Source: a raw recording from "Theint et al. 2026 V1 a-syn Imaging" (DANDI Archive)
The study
Lewy body dementias involve alpha-synuclein aggregates in cortical neurons and impaired visual perception. The authors injected primary visual cortex (V1) of Thy1-jRGECO1a mice with alpha-synuclein pre-formed fibrils, which seed aggregates, or a control solution, and imaged the mice awake through a cranial window over the following months.

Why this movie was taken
It is one of many recordings collected to compare spontaneous and visually evoked activity; it was not chosen for what it shows. The mouse is head-fixed before a black screen, 4 months after injection; its treatment is not stated. Two-photon imaging in upper layers of V1 shows jRGECO1a, a red calcium indicator that brightens when neurons and their processes fire; it does not report aggregates. Left: fluorescence. Right: rise above each pixel's 30th percentile, 0% (black) to +69% (white), smoothed; falls below baseline are not shown and faint flickering grain is photon noise. Clip 0 to 59.6 s of a longer recording; 150 frames, each averaging four raw frames (10 Hz), so 0.4 s apart. Pixels 1.1 µm. Frames were rigidly aligned; motion in depth and bleaching remain uncorrected.

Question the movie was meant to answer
Which neurons or processes change in calcium signal without a visual stimulus, when, how often, and how are these changes distributed across the field?

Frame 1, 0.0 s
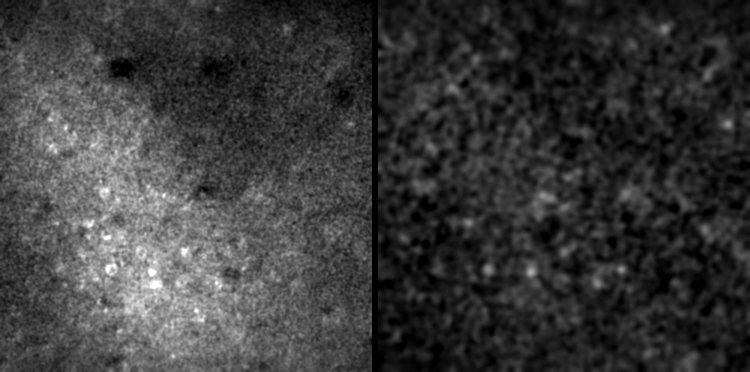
The tissue is upper-layer primary visual cortex of an awake mouse, where pyramidal neurons sit in a dense felt of dendrites and axons, the neuropil. In Thy1-jRGECO1a lines the indicator is carried mainly by pyramidal neurons and carries a nuclear export signal [PMC6181368]. When such a cell spikes, voltage-gated channels admit calcium, jRGECO1a binds it and brightens, then fades as calcium is cleared. In V1 of these lines the signal halves in roughly 0.1-0.2 s after visual responses, against about 0.4 s with viral expression [PMC6181368], so 0.4 s frames catch bursts better than single spikes, and a signal that lasts needs renewed firing. With only a black screen ahead, activity should come mostly from recurrent circuits, thalamic input and changes in arousal or movement. The recording asks whether cells fire separately or together; it cannot show synuclein aggregates or reveal this mouse's treatment.

At the start few individual cells are active. Labelled somata cluster in the brighter neuropil, several as rings because the nucleus is spared, while dark gaps are probably blood vessels. The dim neighbouring territory may lie under a surface vessel or hold less indicator. A few somata sit modestly above their own baseline, and so does the field as a whole, by about 8%. That diffuse rise could be neuropil calcium or an optical change. The fine mottling cannot be separated from photon noise.

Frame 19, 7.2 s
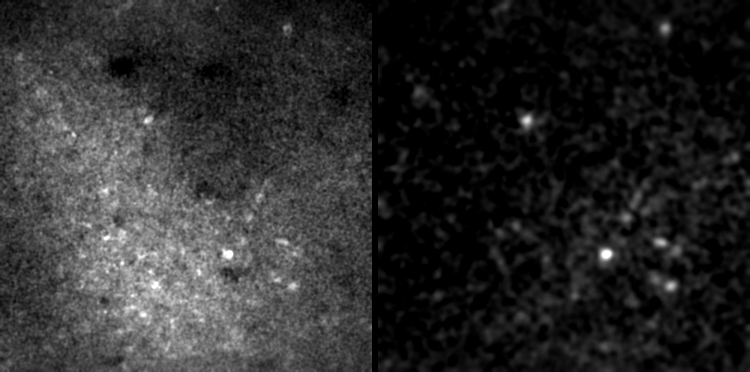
Single neurons are taking turns firing, with no wave or population burst. Different somata brighten at different moments: one in the main cluster and two far from it near 1 s, one right of the cluster at 4.4 s, one in the upper-left group strongly at 4.8 s, one bordering the dim territory at 6.8 s, and now one beside the small dark vessel. The upper-left cell fades over about a second, slowly enough to suggest a short train of spikes, while the border cell has already lost over a third of its signal by 7.2 s. A soma in the dim territory is raised on and off from the start, probably through repeated spiking; a neighbour is raised from 0.8 to 2.8 s and again from 4.0 to 5.6 s. That territory therefore contains labelled, responsive neurons.

At the latest moment two or three cells right of the main cluster are also raised, so shared input could be recruiting them. The whole field is about 6% dimmer than at 6.4 s, which makes some rings fainter, but the same rings remain in view, so there is no sign that different cells have come into focus.

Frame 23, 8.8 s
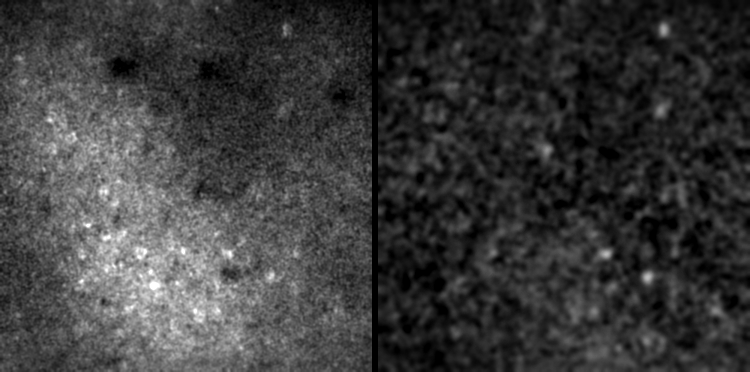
A small group of neurons fires almost together, then falls quiet, so the turn-taking seen earlier is not the only pattern. At 7.6 s three somata in a row across the upper-left group rise together, alongside a cell at the edge of the central dark vessel. The vessel-edge cell has dropped to less than half by 8.0 s, just as the middle of the three peaks and its partners stay raised; all are low by 8.4 s. Shared input or local excitation could recruit such a subset. The tissue brightens by about 6% at their onset, but the rings in view stay the same and these cells rise by about 45-50% over their own surroundings, so real, nearly synchronous spiking is the better reading.

The bright cell beside the small vessel decays over about 1 s from 7.2 s, consistent with a few trailing spikes and then calcium clearance, and is raised again at 8.8 s together with a cell right of the vessel. The dim-territory soma remains elevated. The diffuse rise at 8.8 s covers the whole field, dim territory included, rather than the main cluster alone; it could be shared neuropil activity or an optical change.

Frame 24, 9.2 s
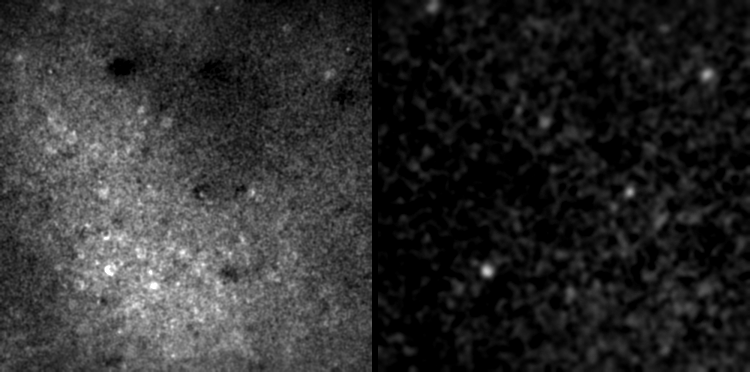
A handful of neurons falls quiet at once while a few others become active, and the tissue as a whole dims by about 7%. The cell beside the small vessel and the soma in the dim territory both drop in this 0.4 s frame, even when measured against their own surroundings. A drop this quick is within the indicator's reach, because in V1 of Thy1-jRGECO1a mice the signal halves in 0.1-0.2 s [PMC6181368]. The dim-territory soma still keeps a weak signal, so its end is not quite abrupt.

A ring-shaped soma in the main cluster now rises most, a cell beside the dark gap right of the central vessel brightens, and another does so near the far right vessel. The rings in the main cluster stay in view across the change and the dark gap was already faintly visible, so this looks mainly like neurons stopping and starting rather than a new plane sliding into focus. The field-wide dimming could be a fall in neuropil activity or lost light, and it deepens the apparent drop of every cell.

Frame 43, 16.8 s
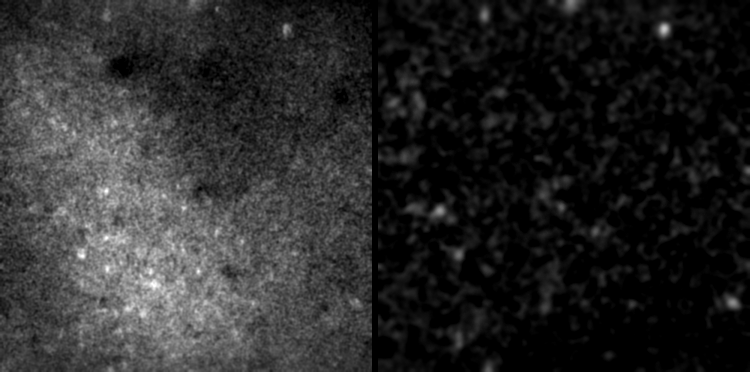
The activity thins almost to nothing and then returns as bursts in single neurons. Two adjacent somata right of the small vessel fire in succession at 10.0 and 10.4 s. At 11.2 and 11.6 s nearly the whole field lies at or below baseline and only one or two somata stand above their surroundings. The rings keep their pattern and dim in proportion to the tissue, so lost light probably contributes, but the scarcity of active cells suggests a quieter network as well.

A ring-shaped soma in the main cluster then bursts at 13.6 s. At 14.4 s a soma in the upper-left group brightens more than any other cell while the rings look much as they did before. By 14.8 s it has been joined by two comparably bright somata, one at the far edge of the same group and one on the left. The first is near baseline by 15.6 s; the left one lasts longer.

Rings in the main cluster blur from 14.8 s onward, so the imaged plane has probably shifted in depth and some of the shared onset at 14.8 s may be focus. The upper-left cell's burst came first and is secure. At 16.8 s, with many rings still weak, the dim-territory soma and several cells near the field's edges appear, so their co-activity may partly be refocusing.

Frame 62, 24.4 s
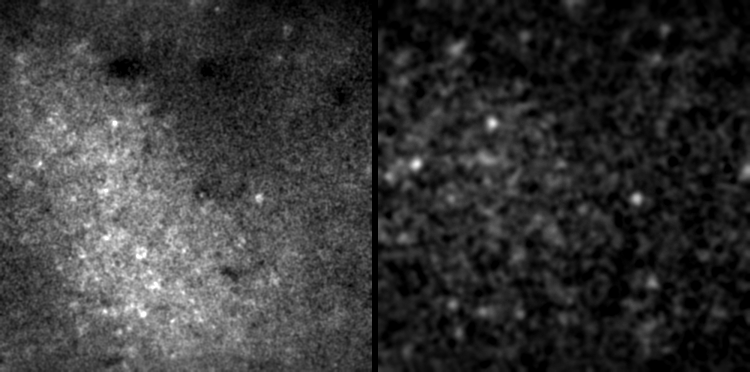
Single neurons still fire in turn, and one bursts repeatedly. A soma at the far edge of the upper-left group peaks at 19.2, 21.6 and 23.2 s, fading each time within about a second. At 20.8 s another soma, at the lower edge of the main cluster, gives the strongest rise after a weaker one at 20.0 s, and is quiet by 21.6 s. Main-cluster rings are back in view from about 18.8 s, which favours spiking over refocusing.

A soma at the right of the main cluster starts a longer episode at 22.8 s, stays strongly raised through 24.0 s and falls by 24.4 s, so it probably spiked repeatedly. The dim-territory soma stays raised from 16.8 to 24.0 s, even after the rings return, so focus cannot explain its signal; repeated firing is more likely. It nearly fades by 24.4 s.

At 24.4 s different somata on the left and one beside the central dark vessel are raised, with a diffuse rise strongest in the upper-left neuropil. The rings do not change as it appears, so shared synaptic input is plausible, although an optical change is not excluded.

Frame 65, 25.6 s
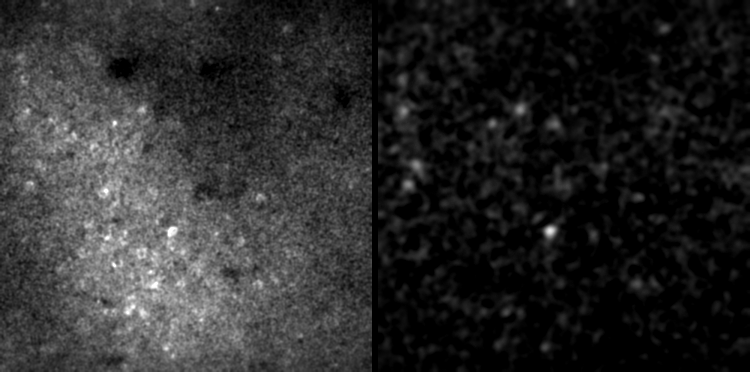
A small, scattered subset of neurons is active and then subsides, rather than the whole network firing. The cell beside the central dark vessel is the best-supported case: it stays bright through 24.8 s, weakens at 25.2 s and is low at 25.6 s, while its ring remains faintly visible. That gradual fade suggests waning spikes followed by calcium clearance. On the left, the lower of two neighbouring somata is strong at 24.8 s, peaks at 25.2 s and then fades, while the upper one is already declining, so the pair is not tightly synchronous.

The soma at the right side of the main cluster, probably the one active for over a second before 24.4 s, is bright at 24.8 s, fainter at 25.2 s and bright again at 25.6 s. Two bursts are the likeliest reading: the indicator halves in 0.1-0.2 s in these mice [PMC6181368], so such a dip is easily fast enough, and nearby rings stay in view throughout. By 25.6 s the diffuse upper-left rise is gone; whether it was shared synaptic input or an optical change remains unresolved.

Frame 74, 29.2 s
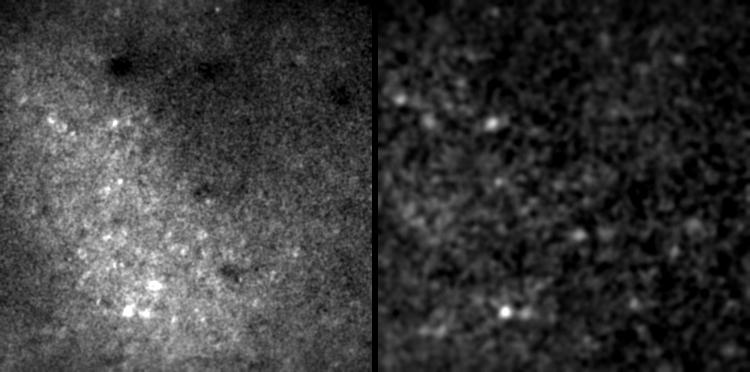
One neuron fires for a sustained period and the activity then passes to others. The soma at the right of the main cluster stays near its strongest signal from 26.0 to 26.8 s, which supports repeated spiking. It falls to a weak signal at 27.2 s and is at baseline by 27.6 s while nearby rings stay visible, as expected when firing stops and calcium is cleared. A soma at the cluster's lower edge bursts at 26.0 s and more strongly at 27.2 s, and is gone by 28.0 s.

At 28.0 s the field lies at or slightly below baseline, a fall of only a few percent with few cells active; lower activity or lost light could explain it. From 28.4 s the rings of the main cluster fade and they stay faint through 29.2 s, so the imaged plane is probably moving in depth. At 29.2 s a lower main-cluster soma rises most, with a weaker neighbour, several upper-left cells and the left neuropil. Shared input could recruit them, but because new cells are coming into focus at the same time their synchrony is uncertain.

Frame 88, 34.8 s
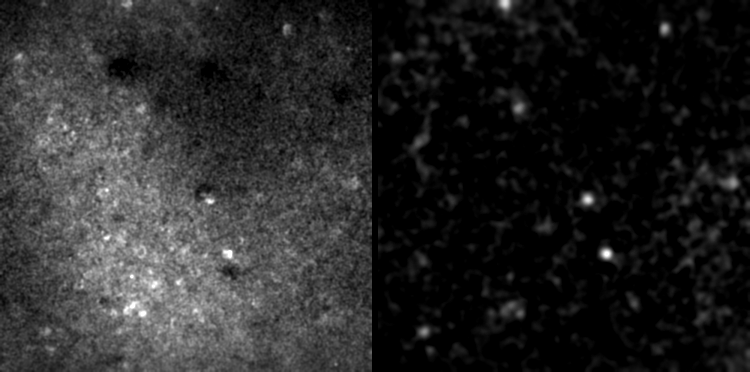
Neurons continue to fire in turn, and one fires in repeated bouts. A soma at the left edge of the field peaks at 30.0, 31.2 and, most strongly, 32.4 s, weakening between peaks, and is quiet by 33.2 s. Other bursts are brief: a main-cluster soma at 30.8 s, and one between the main cluster and the small vessel at 32.8 s, each near baseline 0.4 s later.

Many rings of the main cluster remain faint or replaced by others throughout, so the imaged plane is still displaced in depth; by 32 s it has settled.

A wider group then becomes active. The dim-territory soma and a pair in the lower main cluster rise at 33.6 s, the cell beside the small vessel gives the interval's strongest rise from 34.0 to 34.8 s, and an upper-left soma peaks at 34.4 s. The plane is steady over these moments and the onsets are staggered by a frame or two, so shared input or arousal is likelier than focus, although the neuropil brightens too. At 34.8 s the small-vessel cell stays bright although the tissue around it dims. The central vessel-edge cell, active near 7.6 s, is raised only in that frame.

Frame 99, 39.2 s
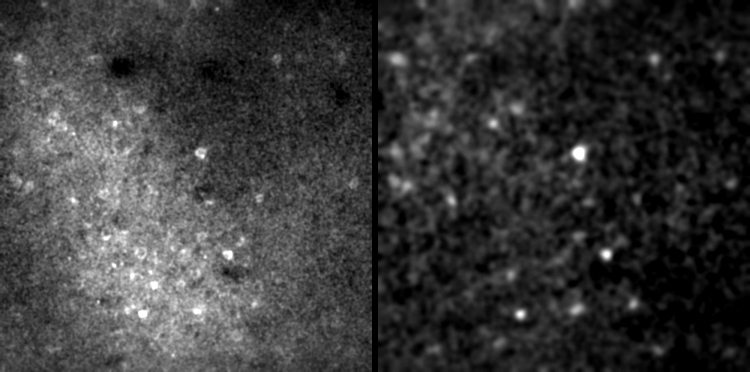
Neurons keep firing in small, shifting subsets, and then an unusually large set brightens. Three upper-left somata are raised together at 36.4 s; one of them was already active at 36.0 s, and by 36.8 s only the lowest stays strongly raised, so common input with separate spiking is plausible. The plane is displaced from the opening one but steady, so focus is a weak explanation.

Slower signals run alongside. A lower-left soma builds from 36.4 s, peaks at 37.2 s and is low by 38.4 s, suggesting repeated spikes. The cell beside the small vessel has not fallen silent since 34.8 s: it weakens gradually, strengthens again at 36.8 and 37.2 s and is quiet only from 37.6 to 38.4 s. A soma at the right edge of the upper-left group is strongly raised from 38.0 to 38.8 s and lower at 39.2 s.

At 39.2 s a ring-shaped soma bordering the dim territory gives the strongest rise, going from a faint signal to a near doubling over its surroundings within one frame, which points to a burst. The small-vessel cell fires again, and about 20 somata across the field stand above their surroundings, more than twice the usual number, with slightly brighter neuropil. Because the rings in view change little, shared input or a change in arousal is more likely than refocusing.

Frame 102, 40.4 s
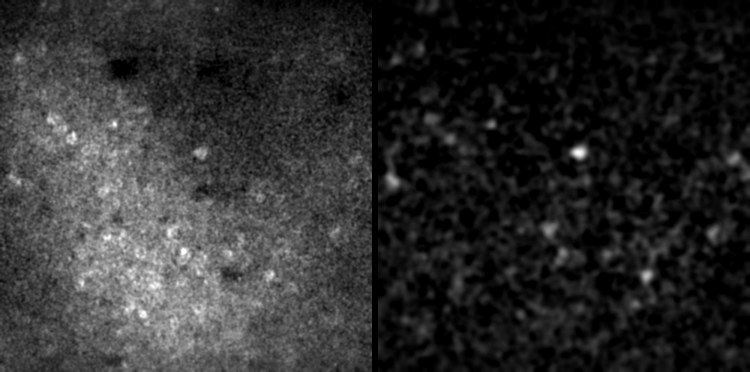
One neuron fires for a sustained period while a wider set of cells joins it briefly. The ring-shaped soma bordering the dim territory stays strongly raised from 39.2 to 40.0 s and is clearly raised, though weaker, at 40.4 s. A signal that lasts over a second needs renewed spikes in this indicator; the late decline fits calcium clearance as firing slows or stops.

At 39.6 s about 22 somata stand above their surroundings, the most so far, and by 40.4 s about 12, so a loosely shared episode begun at 39.2 s is fading. Within it, two adjacent somata or parts of cells near the upper-left dark vessel rise at 39.6 s, and one remains bright at 40.0 s. Two upper-left somata are raised together at 40.0 s, one of them since 39.2 s, and have fallen by 40.4 s although their rings remain visible. Beside the small vessel, one cell weakens as a neighbour above the vessel peaks at 39.6 s; the first is near baseline and the second weak by 40.0 s. The plane is steady until then, so this staggered firing is probably real.

At 40.4 s scattered somata appear as the neuropil falls and the central dark gap widens, so a depth shift may be starting and their onset is less certain.

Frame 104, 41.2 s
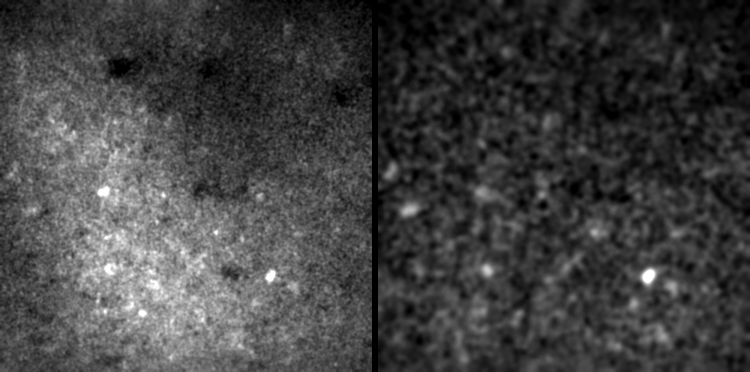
One neuron right of the small vessel, probably a cell seen active there before, builds to a strong burst. Its soma is raised at 40.4 and 40.8 s, then gives by far the largest rise at 41.2 s. Because it stays raised over successive moments and far exceeds its surroundings, accumulating spikes are more likely than refocusing alone, although focus may sharpen the peak.

The ring-shaped soma bordering the dim territory has lost more than half its 40.4 s signal by 40.8 s and is close to its surroundings at 41.2 s, ending its sustained episode. Spread over three frames, this decline fits calcium clearance after the last spikes. Two lower main-cluster somata rise together at 40.8 s; one stays raised at 41.2 s while the other falls back, which suggests separate firing, though the plane was moving as they appeared.

At 41.2 s the whole field brightens by about 12% while rings are indistinct, as expected if the plane is passing back through brighter neuropil; it does not look like population-wide firing, since only a few somata stand out. An upper main-cluster soma looks bright but is only modestly above its own baseline, so it is not a strong burst.

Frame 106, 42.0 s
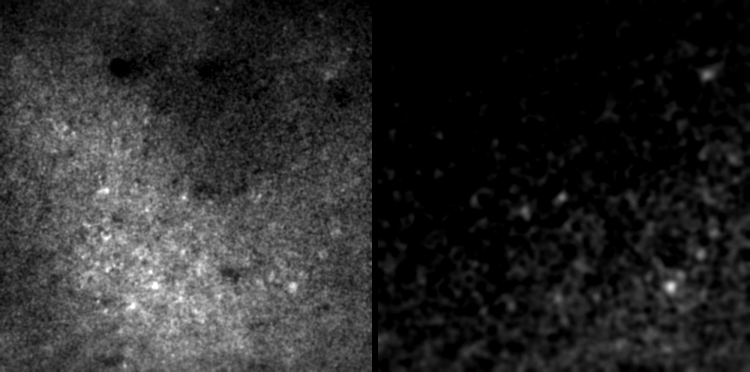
Activity beside the small vessel passes from one neuron to its close neighbour. The cell that burst at 41.2 s falls to a moderate signal at 41.6 s and is near baseline by 42.0 s, a decline that calcium clearance can account for. Its neighbour, moderately raised at 41.2 s, peaks at 41.6 s and is still clearly raised at 42.0 s although most of the tissue dims, which favours a real burst of its own. The exchange at 39.6 s involved a different pair, just above the same vessel, so it is not a repeat between these two cells. They may share input, but the plane is also moving over these frames and could favour one soma and then the other.

By 42.0 s the upper-left part of the field and the dim territory fall to or below baseline while the lower right holds up. The rings of the opening plane return in the main cluster without rising above baseline, so part of this graded loss probably reflects the plane settling back, perhaps with some tilt; a regional fall in neuropil activity cannot be separated from it. A spot at the upper right appears beside a vessel whose outline changes, so its firing is uncertain.

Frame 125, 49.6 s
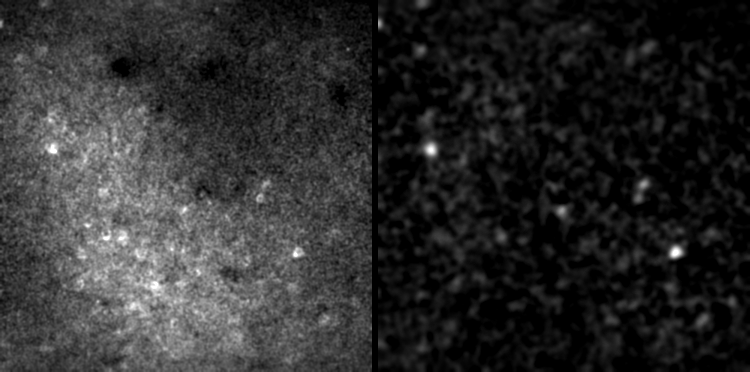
The network passes through a lull and then sparse, turn-taking firing resumes. From 42.4 to 44.0 s the whole field falls progressively below baseline, by about 17% at its lowest. Main-cluster rings stay sharp, so the plane is steady. By 43.2 s only one or two somata stand above their surroundings, and the rings dim only about half as much as the tissue between them. Lost light alone would dim both equally, so reduced spiking and neuropil activity probably contribute. Recovery comes at 44.4 to 45.2 s and reaches the upper left last.

A soma touching the small vessel, on its main-cluster side, rises at 44.4 s, strengthens at 45.6 s, dips, is raised again at 47.2 and 47.6 s and is quiet by 48.0 s, so it probably spiked repeatedly. Two somata low on the left are raised at 45.6 s and one of them again around 47.2 s, while one near the lower edge bursts at 48.0 and 48.4 s.

A ring-shaped soma bordering the dim territory begins to rise at 48.8 s, gives the strongest signal at 49.2 s and is fading at 49.6 s. Two distant somata then dominate: an upper-left one, weakly raised since 46.8 s, and one right of the small vessel that appears within one frame. The rings do not change, so both are probably real bursts.

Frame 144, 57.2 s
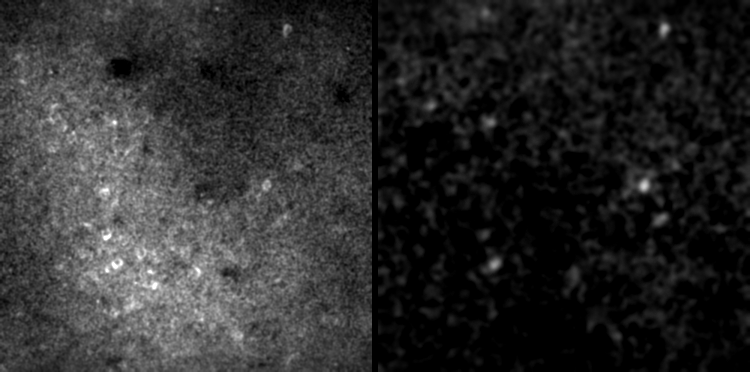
Firing stays sparse and keeps moving between neurons, with two short lulls. The cell right of the small vessel is still raised at 50.8 s and fades by 51.6 s. The upper-left soma stays strong at 50.0 s, drops at 50.4 s and keeps a modest signal to 52.8 s, perhaps from further spikes. The cell near the central dark vessel bursts at 50.8 s and again at 52.8 s, the lower-edge soma fires at 51.6 s, and a soma just above the small vessel gives the strongest rise at 53.2 s, halved by 53.6 s. A soma at the main cluster's left edge fires at 54.0 s.

From 54.4 to 55.2 s and again at 56.4 and 56.8 s the field falls well below baseline. Main-cluster rings remain and dim less than the tissue, and only two or three somata stand above their surroundings, so the network is probably quieter then, with lost light a possible addition. Between the two lulls a soma at the lower edge of the main cluster bursts strongly at 55.6 s and a main-cluster ring brightens at 56.0 s.

By 57.2 s activity returns: the upper-right soma, probably the dim-territory cell seen earlier, strengthens after weaker rises from 53.2 s, and the ring bordering the dim territory rises too.

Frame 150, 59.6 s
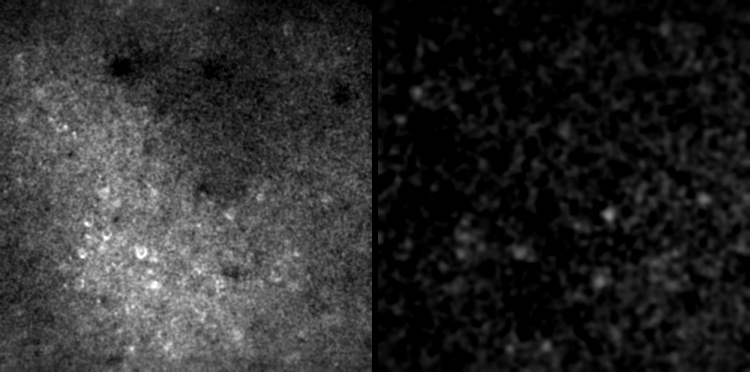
Two main-cluster neurons fire almost together, then recover at different rates. At 58.0 s a soma at the cluster's left edge and a ring-shaped soma near its middle both brighten strongly. The left-edge cell is at its brightest at 58.4 s, has about half that signal at 58.8 s and is nearly gone by 59.6 s. The other falls from its peak but stays moderately raised through 59.2 s, probably with a few more spikes, and is still slightly raised at 59.6 s with its ring clear. The rings around them do not change, so their shared onset is probably real, and the separate time courses point to independent spiking afterwards.

The upper-right soma stays raised, with a dip at 58.0 s, until 59.2 s, supporting repeated firing. The ring bordering the dim territory weakens at 57.6 s, brightens again at 58.0 s and is low by 58.4 s. A steady plane favours two brief bursts over focus.

The clip ends with only weak, scattered rises. Across the minute, activity is sparse and passes between small subsets. No population-wide burst appears; the closest is the set of about 20 somata raised near 39.2 to 39.6 s.

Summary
Pyramidal neurons in upper-layer V1 spike, calcium enters, and jRGECO1a brightens, then fades within a second as calcium is cleared. With no visual stimulus, firing was sparse and passed between small, shifting subsets: typically about 8 somata stood above their surroundings in any 0.4 s frame. Brief bursts occurred in single cells, for example in the upper-left group at 4.8 and 14.4 s, above the small vessel at 53.2 s and at the lower cluster edge at 55.6 s. Other cells stayed raised for longer, probably through repeated spiking: a dim-territory soma from 16.8 to 24.0 s, a right-cluster soma between 22.8 and 26.8 s, a left-edge soma in three bouts from 30.0 to 32.4 s, and a ring-shaped soma at 39.2–40.4 s. Small groups rose together at 7.6, 36.4 and 58.0 s, and about 20 somata did so near 39.2–39.6 s. The imaged plane shifted in depth at about 14.8–18.4 s and again from 28.4 s until it returned at 40.4–42.4 s; it was otherwise nearly steady. Field-wide falls at 11.6, 42.4–44.0, 54.4–55.2 and 56.4–56.8 s came with only a few active somata, so they probably include real lulls in activity. The clip ended with weak, scattered rises.

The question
The movie answers this in good part. Scattered somata across the main cluster, upper-left group, vessel borders and dim territory change without a stimulus, mostly at different times. Some fire once or twice, others often: one upper-left soma peaks at 19.2, 21.6 and 23.2 s, and the dim-territory soma is active in many separate episodes. Numbers of active cells rise and fall together loosely, from one or two in the dimmest frames to about 20 near 39.4 s, and follow the brightness of the whole field. No population-wide burst or travelling wave appears, and no individual process is securely active. Diffuse rises at 8.8 and 24.4 s may be neuropil activity; that at 41.2 s coincides with a depth shift. Exact event rates are limited by 0.4 s frames and by the two depth shifts, which exchange the cells in view. The movie cannot reveal treatment or link activity to aggregates.

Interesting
First, field-wide falls and few active somata go together. During the dimmest frames about 3 somata stood above their own surroundings, against about 9 otherwise, and the same pairing appears in a recording from another mouse whose image barely moved. Simple light loss would not remove somata measured against their surroundings, and after 42 s the rings dimmed only about half as much as the tissue. The network therefore probably passes through brief lulls. Neuropil signals in mouse V1 are known to be coherent over at least 200 µm [PMC5519560], which would fit. Blood absorbing light also changes two-photon signals, but population averages at locomotion onset were about 1% in layer 2/3 [PMC12119086], against falls of 8–17% here. Confidence is moderate. A calcium-insensitive reference fluorophore with pupil and running recordings would test it.

Second, some somata stay raised for seconds while others burst briefly. In these mice the indicator halves in roughly 0.1–0.2 s [PMC6181368], so lasting signals most likely mean continued spiking, through different excitability or input. Confidence is moderate to high. Targeted electrical recording during imaging would separate spiking from slow clearance.

Third, activity seems to pass between close neighbours beside the small vessel at 39.6 s and at 41.2–42.0 s. These were two different pairs, and over the whole minute neither pair's signals were correlated more than chance predicts, so coincidence is a good explanation. Confidence in a connection is low; longer recordings, then paired recording or single-cell stimulation, would be needed.

